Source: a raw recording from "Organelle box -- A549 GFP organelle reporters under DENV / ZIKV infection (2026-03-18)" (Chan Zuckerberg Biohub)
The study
Live A549 human lung adenocarcinoma cells, each well carrying one GFP-tagged organelle marker, were imaged in 3D every 6 hours on a spinning-disk confocal under four conditions: two uninfected replicate wells, Dengue virus and Zika virus. The collection allows organelles and cell form to be compared across these conditions.

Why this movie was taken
It is one field of the uninfected control, well B1, for the MAP4 marker; no virus was added. Left panel: GFP-tagged MAP4, a marker for microtubules, as a maximum projection that may not span the whole cell depth. Right panel: the same field in label-free phase, reconstructed from brightfield, one plane only. There is no nuclear, membrane or infection channel. There are only 4 frames, at 0, 6, 12 and 18 h after the first frame, at 0.353 µm per pixel, so cells can move, divide or detach unseen between frames. Fluorescence is shown with fixed contrast and gamma 0.7, and the brightest parts can saturate; bleaching, drift and focus are not corrected. Fields of one well may overlap. The field was not chosen for what it shows and may be uneventful.

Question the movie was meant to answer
Without virus, what do the cells and their MAP4-labelled microtubules look like over 18 h, and what, if anything, changes?

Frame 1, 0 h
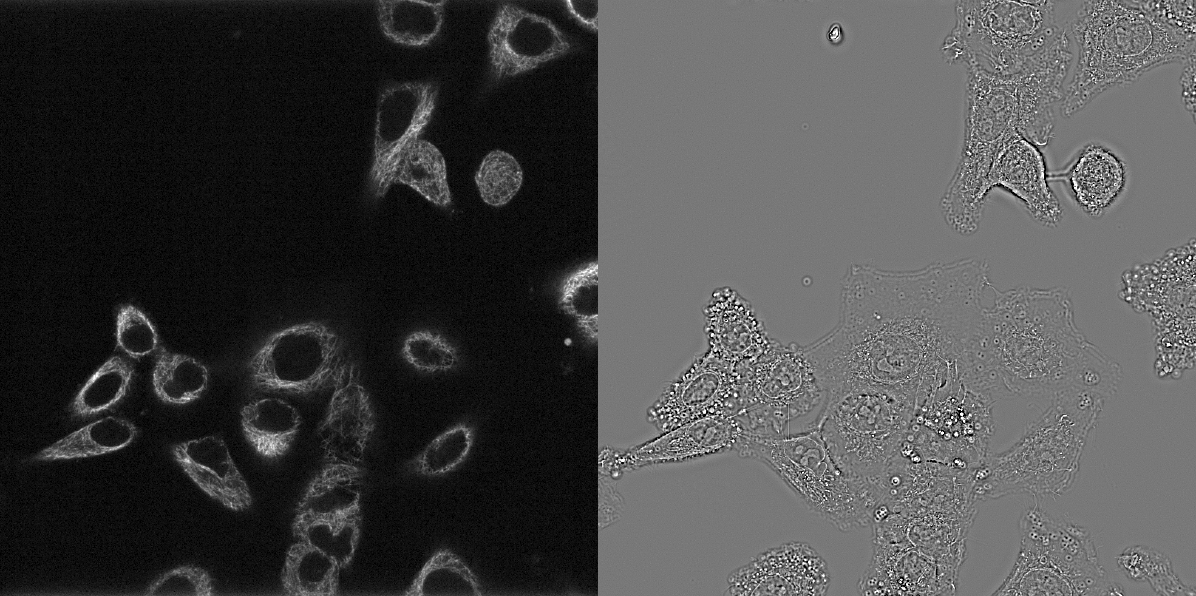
These are A549 cells, a lung adenocarcinoma line of epithelial origin, growing without virus as loose islands with open substrate between them. Their microtubules are tubulin polymers that grow and shrink, position organelles and carry motor-driven cargo, and are rebuilt into a spindle at mitosis. MAP4 binds along the polymer and is known to stabilise it, so MAP4-GFP reports the array. This well sets the baseline of growth, movement and division against which Dengue and Zika effects can be judged.

Most cells are in interphase: MAP4 filaments form a basket around a dark nucleus that excludes the protein, and I see no clear spindle. Some arrays are polarised, with filaments drawn into a tail or a parallel bundle along elongated cells. In the central island, phase shows broad, thin lamellae well beyond the MAP4 signal; the projection probably misses these low regions, so they need not lack microtubules.

Near the upper island, a round cell is joined by a thin bridge to a wedge-shaped neighbour, and both are filled with a tangled MAP4 mesh. They could be daughters late in cytokinesis, re-forming interphase arrays. However, no MAP4 shows in the bridge, so a retraction fibre or membrane tether remains possible.

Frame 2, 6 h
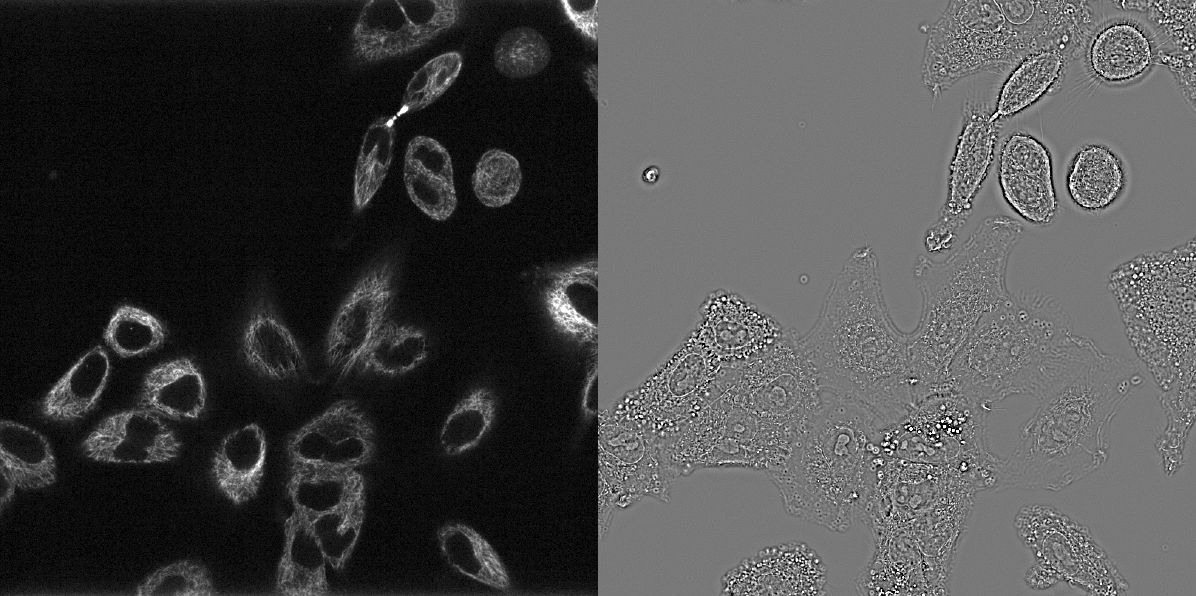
The uninfected culture is proliferating: beside the upper island, two spindle-shaped daughters are joined by an intercellular bridge about 10 µm long and packed with MAP4. Its two intense segments flank a gap of about 1 µm, as expected for bundled microtubules on either side of a midbody. Both daughters already have filamentous arrays around dark nuclei, so mitosis is over and abscission is pending.

Nearby, another cell has rounded on fine retraction fibres. Its MAP4 is dim and diffuse with no nuclear void, and a patch of coarse fibres gathers at the centre. It is probably in mitosis: the interphase array is gone, the nucleus no longer excludes MAP4, and a spindle may be forming, though no poles are resolved.

The round cell from 0 h keeps its tangled mesh and its tether is gone. Beside it, where the wedge-shaped neighbour was, a compact oval cell holds two similar dark nuclei split by a MAP4 band: either binucleate or two closely apposed daughters. Daughters usually respread within hours, so my late-cytokinesis reading of the tether looks weaker.

In the central island, the large-nucleus cell is no longer recognisable; two cells send separate lamellae toward open substrate, with MAP4 filaments fanning into them. It may have divided unseen, or neighbours moved in; filaments crossing their nuclei make nuclear size unreliable.

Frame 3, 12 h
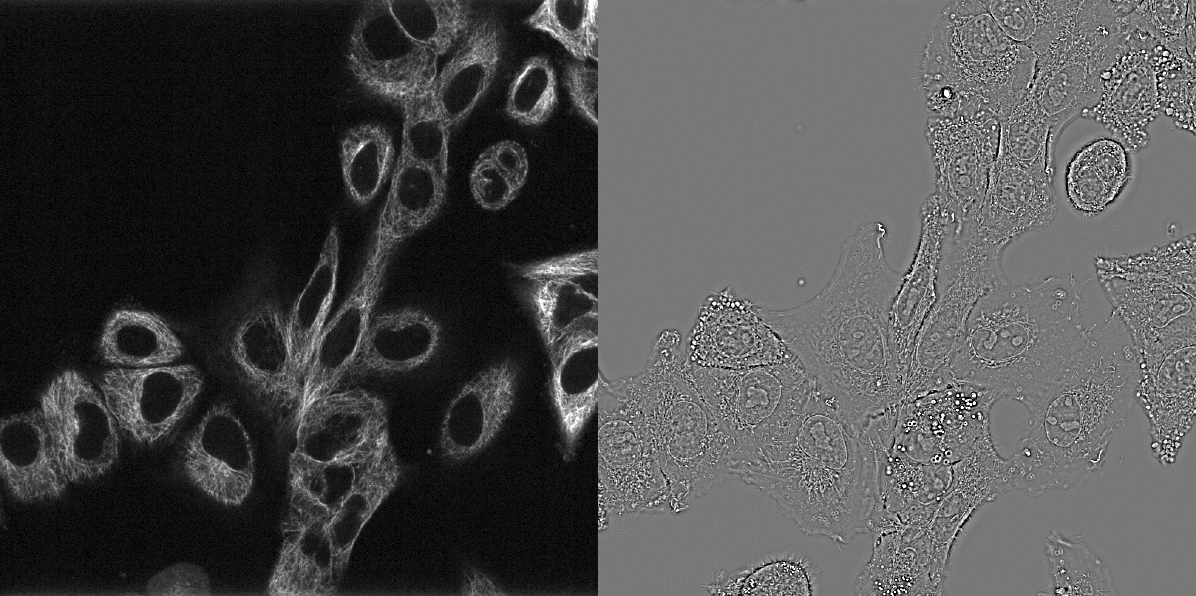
The uninfected cells have completed the join between the upper and central islands by spreading and elongating. A continuous strand of flattened cells now connects them, and MAP4 filaments run in parallel along its narrow part, as expected when microtubules align with a cell's long axis. At 6 h a central-island lamella already lay within a few micrometres of the compact cells, so the central island's advance probably contributed; six-hour sampling hides the rest.

The MAP4-dense bridge is gone, consistent with abscission. Flattened cells lie close to where each daughter was, so both have probably respread, though I cannot trace them individually.

Near the dim, rounded cell of 6 h there is now a flatter, filamentous cell. It could be a product of mitotic exit, but it is rich in granules, and a granule-rich neighbour already stood there, so it is weak support. At the lower edge, a granule-rich cell has rounded in place, with dim, diffuse MAP4 and no nuclear void in the part in view, and is probably in mitosis.

Of the two compact cells beside the daughters, one remains compact. It sits within about 3 µm of the mesh-filled round cell's position, so it is probably that cell, and it now shows at least two nucleus-like voids. Where the oval one was, a flattened part of the strand holds two nuclei, so that cell probably spread.

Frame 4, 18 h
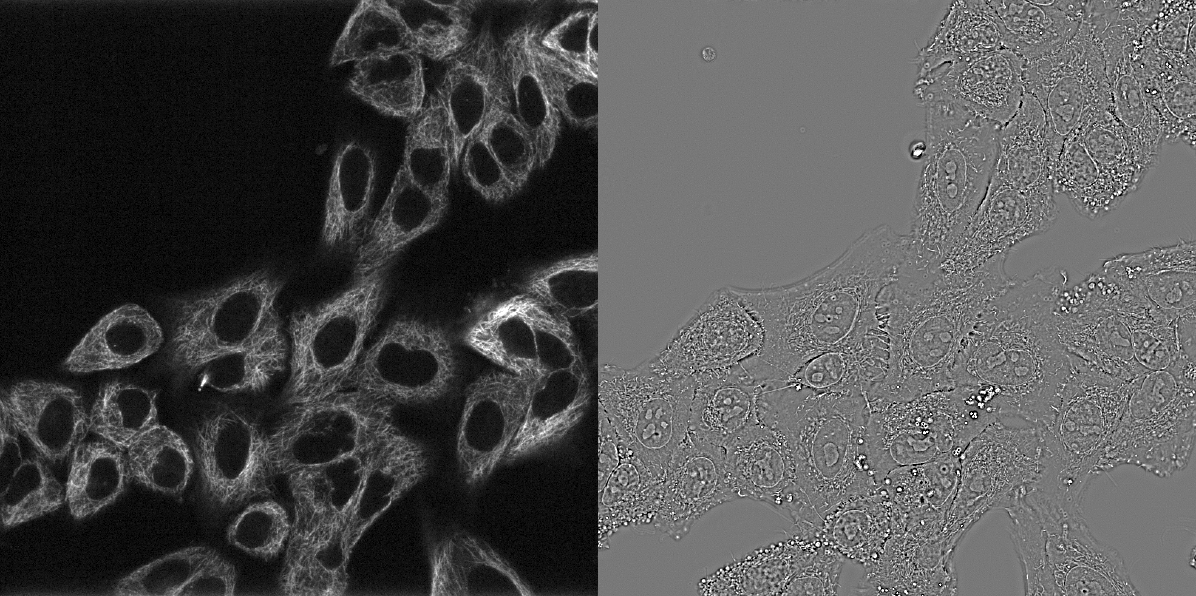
The uninfected culture is becoming a more continuous sheet as cells spread, make contacts and divide; cells now cover about 64% of the field, up from 58% at 12 h. The central island and the right-hand cells meet along a broad front. Along the strand, narrow cells have given way to broader ones with rounder nuclei and fanned MAP4 filaments, probably as new attachments relieve elongation. MAP4 also shows over more of each cell, partly perhaps because the image samples nearer the substrate.

The compact cell has probably flattened against the upper island: two dark nuclei there share a MAP4 basket with filaments between them. It could be binucleate or two closely apposed cells, but its spreading argues against a dying cell.

In the left group, three cells with nuclei near 125 µm² stand where two with nuclei near 200 µm² were, suggesting an unseen division, though migration could contribute. Nearby, an intense MAP4 segment about 4 µm long ends at a small gap and dot, and in phase a thin thread runs on from it to a left-group cell whose nucleus lies about 37 µm away. These are probably daughters late in cytokinesis; the thread's lack of MAP4 suggests that its microtubules there have gone, so the segment may soon be a remnant.

At the lower edge, the granule-rich cell has spread again, and two nuclei with filamentous arrays lie in its place, as expected after mitosis.

No general loss of microtubules is visible over 18 h; the baseline is growth with changing cell shape.

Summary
A549 cells use microtubules to organise their interior and support their shape, and rebuild them into a spindle to divide. MAP4-GFP reports polymer because MAP4 binds along it. At 0 h, loose islands held mostly interphase cells, with filament baskets around dark nuclei. At 6 h, two daughters shared a MAP4-dense intercellular bridge about 10 µm long, late in cytokinesis. Nearby, a rounded cell had dim, diffuse MAP4 with coarse fibres at its centre and no nuclear void, probably in mitosis. By 12 h the bridge was gone, consistent with abscission, and another dim, rounded cell appeared at the lower edge. Elongated cells with parallel filaments now connected the upper and central islands. By 18 h two nuclei with filamentous arrays lay where the lower-edge cell had rounded, and a second, thinner bridge joined a central cell to the left group. Broader cells with fanned arrays replaced the narrow ones, and the right-hand cells had joined the sheet. Cell cover rose from about 47% to 64% of the field, through spreading, division and probably migration.

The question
The movie answers this partly. Without virus, the cells kept filamentous MAP4 arrays at all four time points, with no general collapse. What changed was cell form and arrangement: cells spread, elongated and joined (12 and 18 h), while dividing. One pair was finishing division at 6 h and probably another at 18 h, and the lower-edge cell rounded and then respread with two nuclei. What became of the 6 h rounded cell is uncertain. Six-hour gaps prevent reliable lineage tracing, so division and migration cannot be apportioned. MAP4 covered about 38% of the cell area at 0 h and 71% at 18 h. Other uninfected fields rose too, so this is not peculiar to this field, but flattening and a changed sampling depth cannot be separated. With fixed contrast and saturation as well, microtubule amount cannot be judged. One field cannot establish the well's normal range or show how infected cells differ.

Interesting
1. Two compact neighbours at 6 h, one mesh-filled and round, one oval with two nuclei, probably both spread later into flattened regions with paired nuclei (12 and 18 h). They may be binucleate after failed cytokinesis, or each may be two daughters that stayed apposed. Low confidence, since identity rests on position. Nuclear and membrane dyes with 10-minute imaging would decide.

2. The 6 h bridge held two intense MAP4 segments around a gap. At 18 h only one short segment was seen, with a MAP4-free thread leading on to another cell. Bridge microtubules may be lost on one side of the midbody before the other, or the thread may lie outside the imaged depth. The first bridge is fairly certain, the second probable. Compare MAP4 with tubulin and a midbody marker at short intervals, then deplete MAP4 and time abscission.

3. A cell in the central island looks packed with refractile granules in phase from 0 to 12 h, apparently the same cell; by 18 h the granules are fewer and more scattered. These could be lipid droplets, lamellar bodies or vacuoles, perhaps reflecting metabolic state or stress. Moderate confidence in persistence, low in identity. Neutral-lipid and lysosomal dyes would separate them.

